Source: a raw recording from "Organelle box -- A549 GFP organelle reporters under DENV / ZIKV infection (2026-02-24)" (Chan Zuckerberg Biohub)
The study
Live A549 human lung adenocarcinoma cells, each well carrying one GFP-tagged organelle marker, were imaged in 3D every 6 h on a spinning-disk confocal, either uninfected (two wells) or infected with dengue or Zika virus.

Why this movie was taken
It is one of 9 fields from the Zika well D3 with this marker; dengue (well C3, 9 fields) and uninfected (wells A3 and B3, 17 fields) fields were filmed for comparison. Nobody chose it for what it shows. Left: GFP-tagged VPS35, a marker for retromer/endosomes, as a maximum projection that may not span the cells' whole depth; reduced in size, gamma 0.7, fixed contrast, brightest parts can saturate. Right: label-free phase of the same field, one plane. 0.352 µm per pixel. Only 4 frames, at 0, 6, 12 and 18 h after the first; filming began a few hours after virus was added, exact delay and dose not given. No channel reports which cells are infected. Cells can move, divide or detach unseen between frames. Bleaching, drift and focus are uncorrected; fields of one well may overlap and are not independent replicates.

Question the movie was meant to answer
Do the VPS35 signal, cell shape or cell number change over 18 h in a Zika-infected well, and does any change differ from uninfected wells?

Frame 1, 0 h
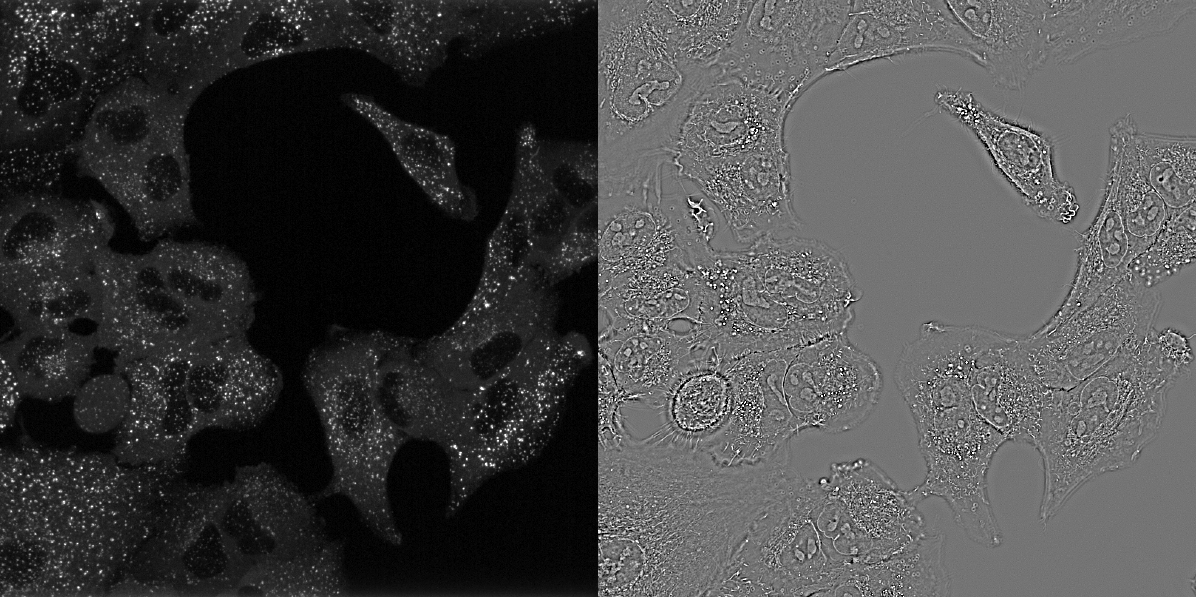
These A549 cells sort membrane cargo with retromer, a complex in which VPS35 is the scaffold. VPS35 cycles between a cytosolic pool and endosomes, where retromer helps send receptors back to the Golgi or plasma membrane instead of letting them go on to lysosomes. GFP-VPS35 shows both pools here: a dim haze that mostly spares the nuclei, and many small puncta, probably endosomes, scattered through the cytoplasm.

Zika virus is known from other work to enter by endocytosis, fuse from acidified endosomes and replicate on ER membranes, so the experiment asks whether infection disturbs this sorting system, cell shape or survival. Which cells are infected is unknown, and this frame, already hours after virus addition, is not a pre-infection baseline.

For now most cells are flat, spread and in contact, with intact nuclei and nucleoli, forming an incomplete sheet around open substrate. One spindle-shaped cell sits alone in the gap. Endosome brightness varies between neighbours: one cell in the close-up carries the largest, brightest puncta, another has many of middling brightness, and those between have fine, dim ones, which could reflect expression level, endosome clustering or infection. One of the dim cells already has a crescent nucleus with puncta gathered in its hollow. One rounded cell with radiating retraction fibres, fine dim puncta in a diffuse haze and no nuclear shadow is probably in mitosis, though early detachment is possible.

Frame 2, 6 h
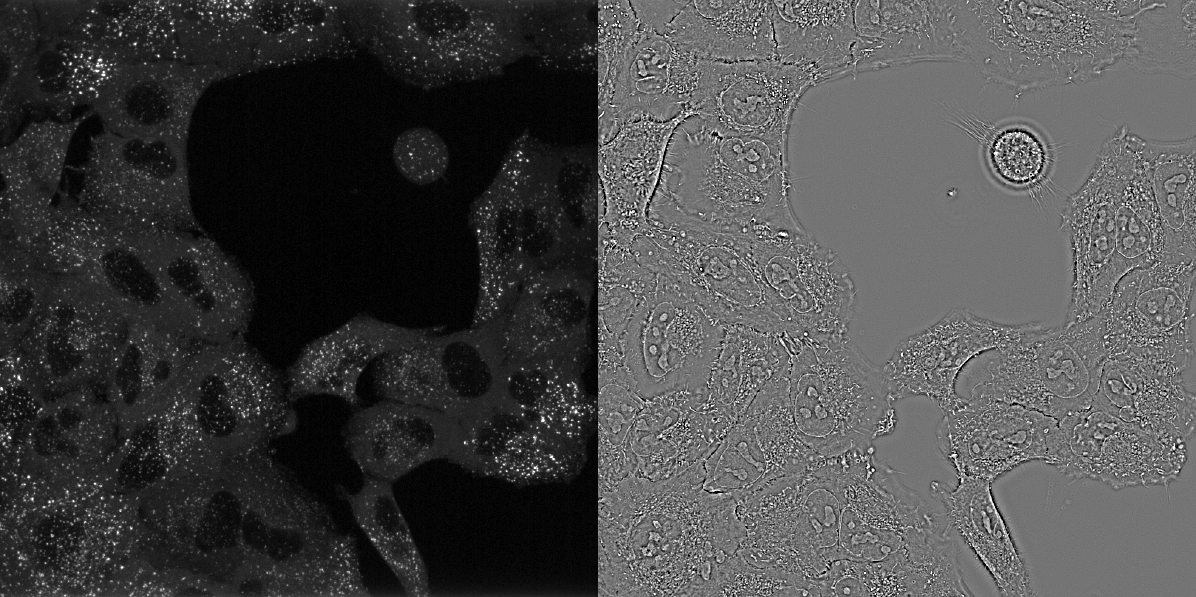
The cells are still moving, and probably dividing, rather than showing obvious virus-induced damage. The left side of the sheet has closed most of its small gaps and the right-hand group has rearranged around new openings, while nuclei and nucleoli remain intact.

The lone spindle cell has probably rounded for mitosis: a sphere with retraction fibres sits near its former place, with discrete VPS35 puncta in a diffuse haze and no nuclear shadow. Early detachment remains possible. The earlier rounded cell is gone and flat cells occupy its place, which fits division and respreading, though loss was not excluded.

Where one cell carried large, bright endosomes, two adjacent cells now do. They may be daughters that shared its endosomes, which would make a heritable trait such as reporter level more likely than a spreading infection effect. Their puncta crowd beside the nuclei, as in one upper-left cell, but most cells keep scattered endosomes, so no field-wide retromer change is evident.

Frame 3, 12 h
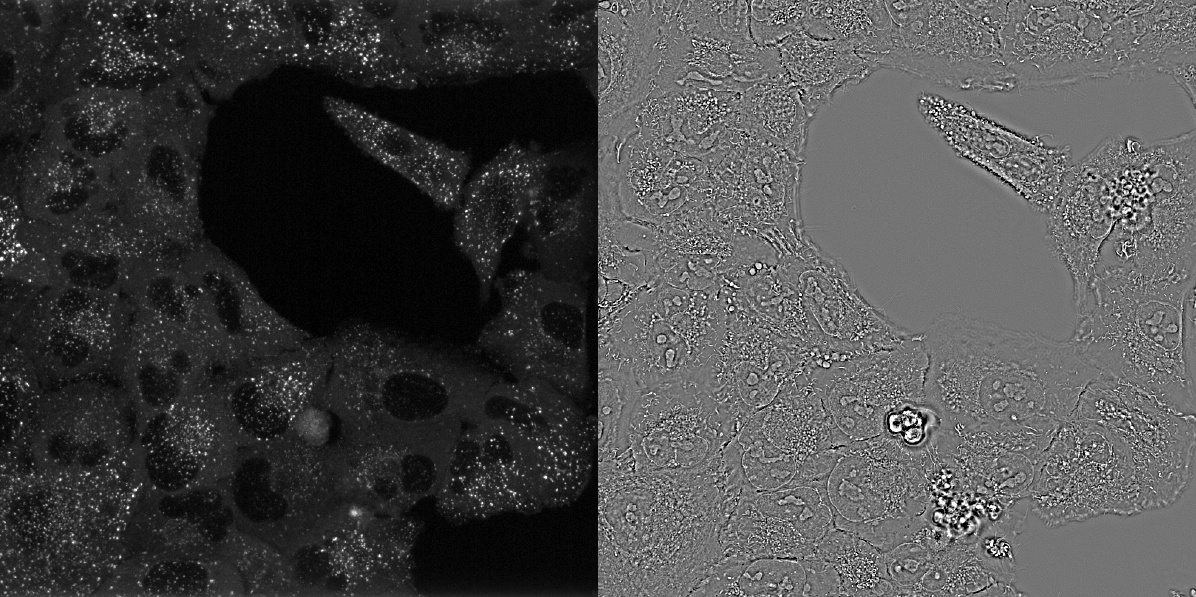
The sheet is still migrating and closing gaps, but the first likely cell deaths now appear. Cells have filled the channel between the left sheet and the lower part of the right-hand group, while the large central opening remains. Where the rounded cell was, there is now an elongated, attached body with two nuclear outlines in phase, one behind the other. These are probably two daughters still lying end to end, which would support mitosis, though one binucleate cell or a migrant could look the same. The tapered cell touching it more likely belongs to the right-hand group, which had a cell with similar VPS35 puncta along this edge at 6 h.

Phase shows new refractile clusters resembling apoptotic bodies on the right-hand cells and near the former lower spindle cell, which is no longer identifiable. One compact body contains mostly diffuse VPS35, as expected if endosomal organisation is lost during death. These may be virus-killed cells, ordinary losses or debris from elsewhere.

Several living cells have indented nuclei with VPS35 puncta gathered alongside, and in two upper-left cells a few small VPS35-free compartments flank the nucleus. Zika's ER-derived replication compartment is known to sit beside the nucleus at the centrosome and press it into a bean shape (PMC8699624), but crowding could too, and one such nucleus was present at 0 h. Most cells retain discrete endosomes, so retromer has not collapsed field-wide.

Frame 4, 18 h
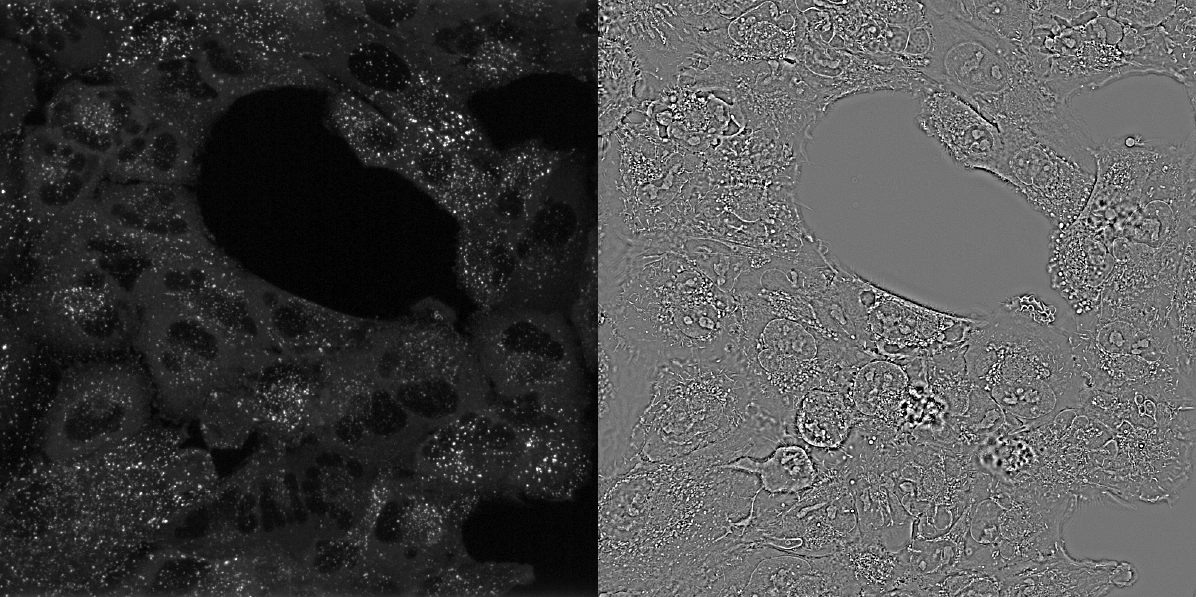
The cells now show their clearest candidate for a virus effect: several contain multiple compartments that exclude cytosolic VPS35. At the upper left and lower centre, rounded or finger-like voids, too numerous to be one ordinary nucleus per cell, divide the haze, and some ring a core of endosomes. Lobed or fragmented nuclei are the likeliest reading, since those sampled at the lower centre are about as dim as neighbouring nuclei and, in phase, some have thin envelope-like outlines and streaks resembling nucleoli. Zika's replication compartment forms at the centrosome and deforms the nucleus in other cells (PMC8699624), so one in the core could cause this. Zika-induced ER vacuoles (PMC6971992) or overlapping cells remain possible for some voids.

Near the lower-centre debris, two cells have become compact, one with retraction processes, and a small gap has opened beside them. They may be detaching, or rounding for division. Meanwhile, the elongated pair has spread into two cells, each with its own nucleus, and joined the upper sheet, narrowing the large central opening, so migration continues.

Retromer remains on discrete endosomes in most cells, including one with bright puncta still crowded by its nucleus, and has not been lost field-wide. At this time three fields of this Zika well held 4 to 12 cells with such multiple voids and three uninfected fields 0 to 3, so the change goes with the Zika well, though one well cannot prove the cause.

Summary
A549 cells use retromer, scaffolded by VPS35, to retrieve receptors from endosomes before lysosomes degrade them. GFP-VPS35 appears throughout as puncta, probably endosomes, over a cytosolic haze. At 0 h, a few hours after virus addition, the cells formed an incomplete sheet with mostly intact nuclei and scattered puncta. By 6 h they had closed small gaps, and a lone spindle cell had probably rounded for mitosis. At 12 h an elongated body with two nuclei lay near that site, probably its daughters, and by 18 h two separate cells had spread there. Refractile clusters at 12 h suggested the first deaths, and some cells had puncta gathered in nuclear indentations. By 18 h the sheet had narrowed the central opening further, several cells contained multiple VPS35-free compartments, probably lobes of misshapen nuclei, and two cells near the debris had become compact. The system therefore kept migrating, and probably dividing, with endosomal retromer present in most cells. Zika is known to remodel ER beside the nucleus and deform it (PMC8699624), so late changes could reflect infection, but no infected cell was identified.

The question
This movie, set beside two more fields of its well and three uninfected fields, answers partly. VPS35 shows no Zika-specific bulk change: the share of signal in puncta fell from about 28 to 22% here, and from 24 to 21, 27 to 23 and 32 to 31% in the uninfected fields. Perinuclear clustering also occurs in uninfected cells, and one nucleus here was already indented at 0 h. Cell and nuclear shape do differ: at 18 h, in a by-eye count of shuffled, unlabelled tiles, cells with multiple void compartments numbered 9 here and 12 and 4 in the other Zika fields, against 3, 2 and 0 in uninfected ones. Area of strong phase texture rose 1.6- to 2-fold over 18 h in the Zika fields but 0.8- to 1.3-fold in uninfected ones, though focus could contribute. Cells covered 64% of this field at 0 h and 85% at 18 h; uninfected fields went from 46–69% to 88–100%. Coverage is not cell number, which was not counted, and division, migration and death are mixed. Candidate deaths first appear at 12 h, but rounded and blebbed cells occur in an uninfected field too. One Zika well, with no infection marker or pre-infection frame, cannot prove that the virus caused the difference.

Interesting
1. Several cells at 18 h contain ringed or finger-like spaces excluding VPS35, some around a core of endosomes. Lobed nuclei wrapped round a viral replication compartment at the centrosome would explain outlines and streaks like those of nuclear envelopes and nucleoli; ER vacuoles are an alternative. I am fairly sure of the exclusion and of its excess in the Zika well, less sure of its identity. DNA, lamin, ER and double-stranded RNA staining with 3D stacks would separate these.

2. Some endosomes gather in nuclear indentations. A juxtanuclear viral compartment, or normal centrosomal clustering, could both press on the nucleus; similar clusters beside indented nuclei in uninfected fields favour the second for at least some cells. Staining centrosomes, Golgi and viral RNA, and disrupting dynein, would test it.

3. Refractile debris on the right-hand cells at 12 h is still there at 18 h while those cells remain spread. It could be stuck to the surface or being engulfed, which might load endosomes with dead-cell material and possibly virus. Persistence is fairly clear, engulfment a guess. Annexin V, a pH-sensitive dye on dying cells and imaging every few minutes would distinguish these.

